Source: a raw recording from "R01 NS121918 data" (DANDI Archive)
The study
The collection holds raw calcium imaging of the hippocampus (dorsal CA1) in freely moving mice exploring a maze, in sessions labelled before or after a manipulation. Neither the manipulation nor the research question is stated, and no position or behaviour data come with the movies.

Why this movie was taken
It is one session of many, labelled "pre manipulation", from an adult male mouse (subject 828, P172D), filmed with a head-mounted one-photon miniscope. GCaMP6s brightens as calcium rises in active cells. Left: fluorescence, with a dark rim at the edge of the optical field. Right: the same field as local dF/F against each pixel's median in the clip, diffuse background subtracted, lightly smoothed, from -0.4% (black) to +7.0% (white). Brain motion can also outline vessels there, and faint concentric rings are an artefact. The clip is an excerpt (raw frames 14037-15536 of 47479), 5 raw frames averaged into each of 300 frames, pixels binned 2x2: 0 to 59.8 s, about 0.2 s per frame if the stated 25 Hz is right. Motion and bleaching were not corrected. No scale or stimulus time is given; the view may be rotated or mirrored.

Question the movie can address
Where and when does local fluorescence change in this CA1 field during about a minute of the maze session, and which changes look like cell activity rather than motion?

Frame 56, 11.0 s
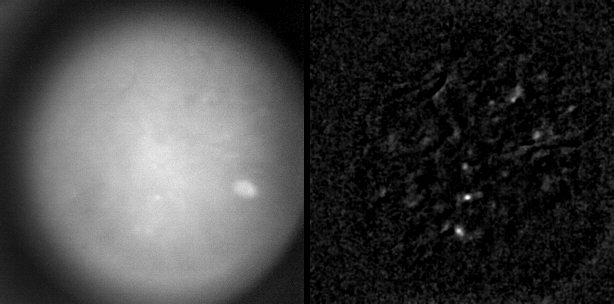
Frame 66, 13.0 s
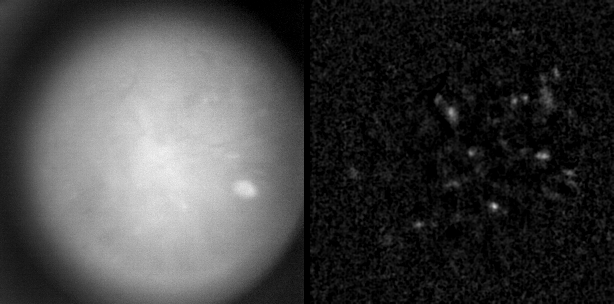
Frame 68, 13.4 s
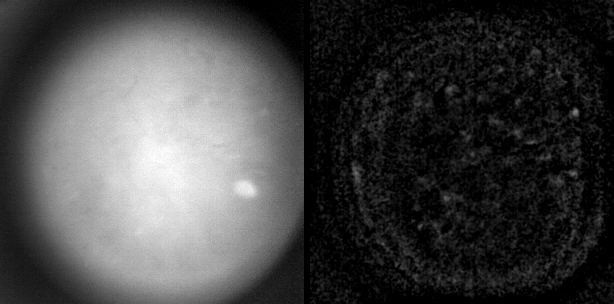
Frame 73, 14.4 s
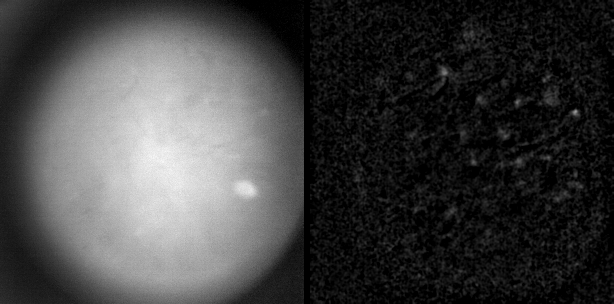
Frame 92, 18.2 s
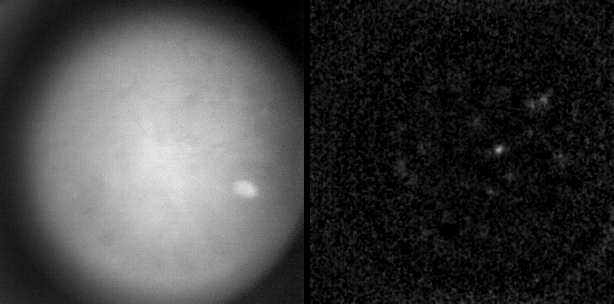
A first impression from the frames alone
A second cell set recurs three times, at 10.2, 35.8 and 49.4 s. Seen: the upper cell, its partner, the elongated structure and a weak spot below centre occupy matching places at all three times. Between 10.2 and 35.8 s about eight positions match, including faint ones above the centre and in the lower field. The notes described these frames without linking them. The two leading cells vary in relative brightness: the inner one leads at 10.2 s and the upper one at 35.8 s. Inference: varying amplitudes with fixed membership would suit repeated recruitment of the same neurons. The elongated structure partly follows vessel contrast, so a recurring depth of the brain is a serious alternative.

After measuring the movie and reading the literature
Same memory-area cells fire in order three times
In one mouse moving through a maze, overlapping sets of hippocampal cells lit up in similar order three times in one short clip, most simply (though untested, because nobody tracked the mouse) because it passed the same stretch of maze three times.

First, what could not be tested: the cause. Tying the firing to place needs position, and none was released. What follows concerns one clip of one mouse.

The first reader saw one cell set return at 10.2, 35.8 and 49.4 s. It returns at 3 of 3 times, more as a sequence than as a fixed set. In registered data re-derived from the fluorescence panel, patterns at frames 51-52, 179-180 and 248 correlate at 0.71-0.76 for the best pairs. Of 115 sites, 12 are active in all three windows, out of 28, 32 and 23 active; none of 4738 random triplets reached 12, although the windows were picked for likeness. The first occurrence, used as a template, finds the other two and no comparable match.

A cell above centre fires first, then an inner one, then the upper one. Forward order scores more than twice reversed order for all three pairs of passes, after motion regression and without the elongated structure and these leading cells. Among the 12 members, agreeing cell pairs outnumber disagreeing ones 45 to 9, 41 to 5 and 30 to 15; the last comparison is not significant by rank correlation. Passes 1 and 2 go on matching at unequal pace, whereas pass 3 does not share that continuation (24.9 against 6.7 and 5.1). The reader's swap in leading cell is largely phase, and member amplitudes are similar across passes (0.80-0.91).

A focus change was the serious alternative, and it is not fully gone. Texture away from cells carries a weaker echo that is also ordered, and the upper and elongated sites covary with oval sharpness. This may be out-of-focus cell light; I cannot separate it from motion. Against focus as the main cause, early and late members are uncorrelated (r = 0.05) and oval sharpness differs between pass 1 and the others. Frame averaging and excerpting cannot create matches this far apart, though averaging blurs order.

The simplest explanation, inferred, is place-cell-like firing on three crossings of one maze segment; internally generated sequences remain possible. Same-order recurrence appears in 3 of 3 other movies by one score, but only 1 of 3 by an earlier one.

No source paper was found. The nearest paper opened, PMC8775446, already describes CA1 place coding over repeated laps; PMC7229120 describes trajectory-dependent cells. Nothing is new in principle. In practice, repeated passes may be readable here without tracking. Events roughly halve in one frame in all four movies, fast for GCaMP6s at 0.2 s, so the stated clock is doubtful.

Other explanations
1. FOCUS/DEPTH OR MOTION (0.06 as main cause). For: texture over 7 px from ROIs correlates at these pairs (mostly 0.20-0.28, against 0.57-0.68 for cells) and itself aligns forward better than reversed (7.0/5.2/7.6 against 3.8/2.2/3.6; p = 0.010, 0.002, 0.002). That may be out-of-focus light from active cells, undetected cells, or motion; I cannot separate these. The upper and elongated ROIs covary with oval sharpness (-0.34, -0.44). Against: members are not in fixed proportion (A/inner r = 0.05, inner/upper 0.38); order survives motion regression and removal of the suspect structures; oval sharpness is about -0.7 to +1.0 SD in pass 1 but -0.5 to -1.9 SD in passes 2 and 3.
2. CHANCE (<0.01): membership, order and shift nulls.
3. TIME-CELL OR INTERNALLY GENERATED SEQUENCES (0.10): fits the order; cannot be excluded without tracking.
4. SHARP-WAVE REPLAY (<0.03): the sequences are much slower than replay (established knowledge).
5. UNORDERED FIXED ASSEMBLY, close to the reader's version (0.05): forward beats reversed, but the pass 2-3 member order is weak.
PROCESSING: the three times are far apart and the clip is a continuous excerpt with no duplicated frames, so averaging 5 raw frames cannot create the recurrence; it does blur order within a step, hence many ties. The supplied panel's per-pixel median and background subtraction were not relied on, but my re-derivation uses a similar subtraction. The excerpt (1500 of 47479 raw frames) limits it to three passes.
CLOCK: events drop to 0.50-0.64 of peak in one frame in all four movies, fast for GCaMP6s at 0.2 s; PMC8775446 used a lower limit of 500 ms for its decay time. The true interval may be longer (inferred).

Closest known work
Nearest opened: PMC8775446 (passages read). Same: CA1 miniscope imaging in mice freely running laps of a circular track, place cells found, track geometry compared with an embedding of population activity. Differs: position tracked; other mice and maze. Left as new: nothing in principle, only this instance, read without position data.
PMC7229120 (passages read): one-photon CA1 GCaMP6f on a figure-8 maze, place cells and trajectory-dependent splitter cells. Same: could explain a shared segment and then divergence. Differs: trajectories known, many sessions.
PMC6554434 (abstract opening only): unsupervised detection of recurring cell-assembly sequences. Same: order without behaviour. Differs: a method paper.
PMC12884766 (abstract opening only): one-photon CA1 place fields in maze navigation up to 56 days. Differs: drift across days.

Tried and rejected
- First ROI scaling by MAD underweighted often-active cells; its rank-order test had 2-5 common cells, with rho -0.03 and -0.32 for two pairs, uninformative. Replaced by frame-difference noise in a check.
- A check's alignment (forward 4.32, null maximum 1.91; reverse 2.17, null maximum 2.00) runs through low-similarity stretches, so its endpoints are not used.
- The long-path score in other movies: other3 85.7, below its null mean 104.9; other2 76.2, under its null 95th percentile 79.8; only other4 passed, 168 against 136. The local diagonal score was chosen after that.
- Reverse traversal in this movie: best score 2.30 against null maximum 2.33, though high reverse scores were more numerous than in the null (43 against 23). Not claimed, not excluded.
- Cell-free texture whole-clip alignment (25.1) has no null of its own.
- A fourth pass near frame 99, where the inner cell fires: the population does not match.
- Frame 54 against 181 or 250 matches weakly (0.24, 0.13).
- Divergence test: random windows for 56-78 gave a 95th percentile of 28.6, but they include the matching window itself, so no p value is quoted.
- Lead-in: 20-43/150-173 score 15.5, 150-173/219-242 20.1, 20-43/219-242 only 6.9; no null run.
- A check search was irrelevant.

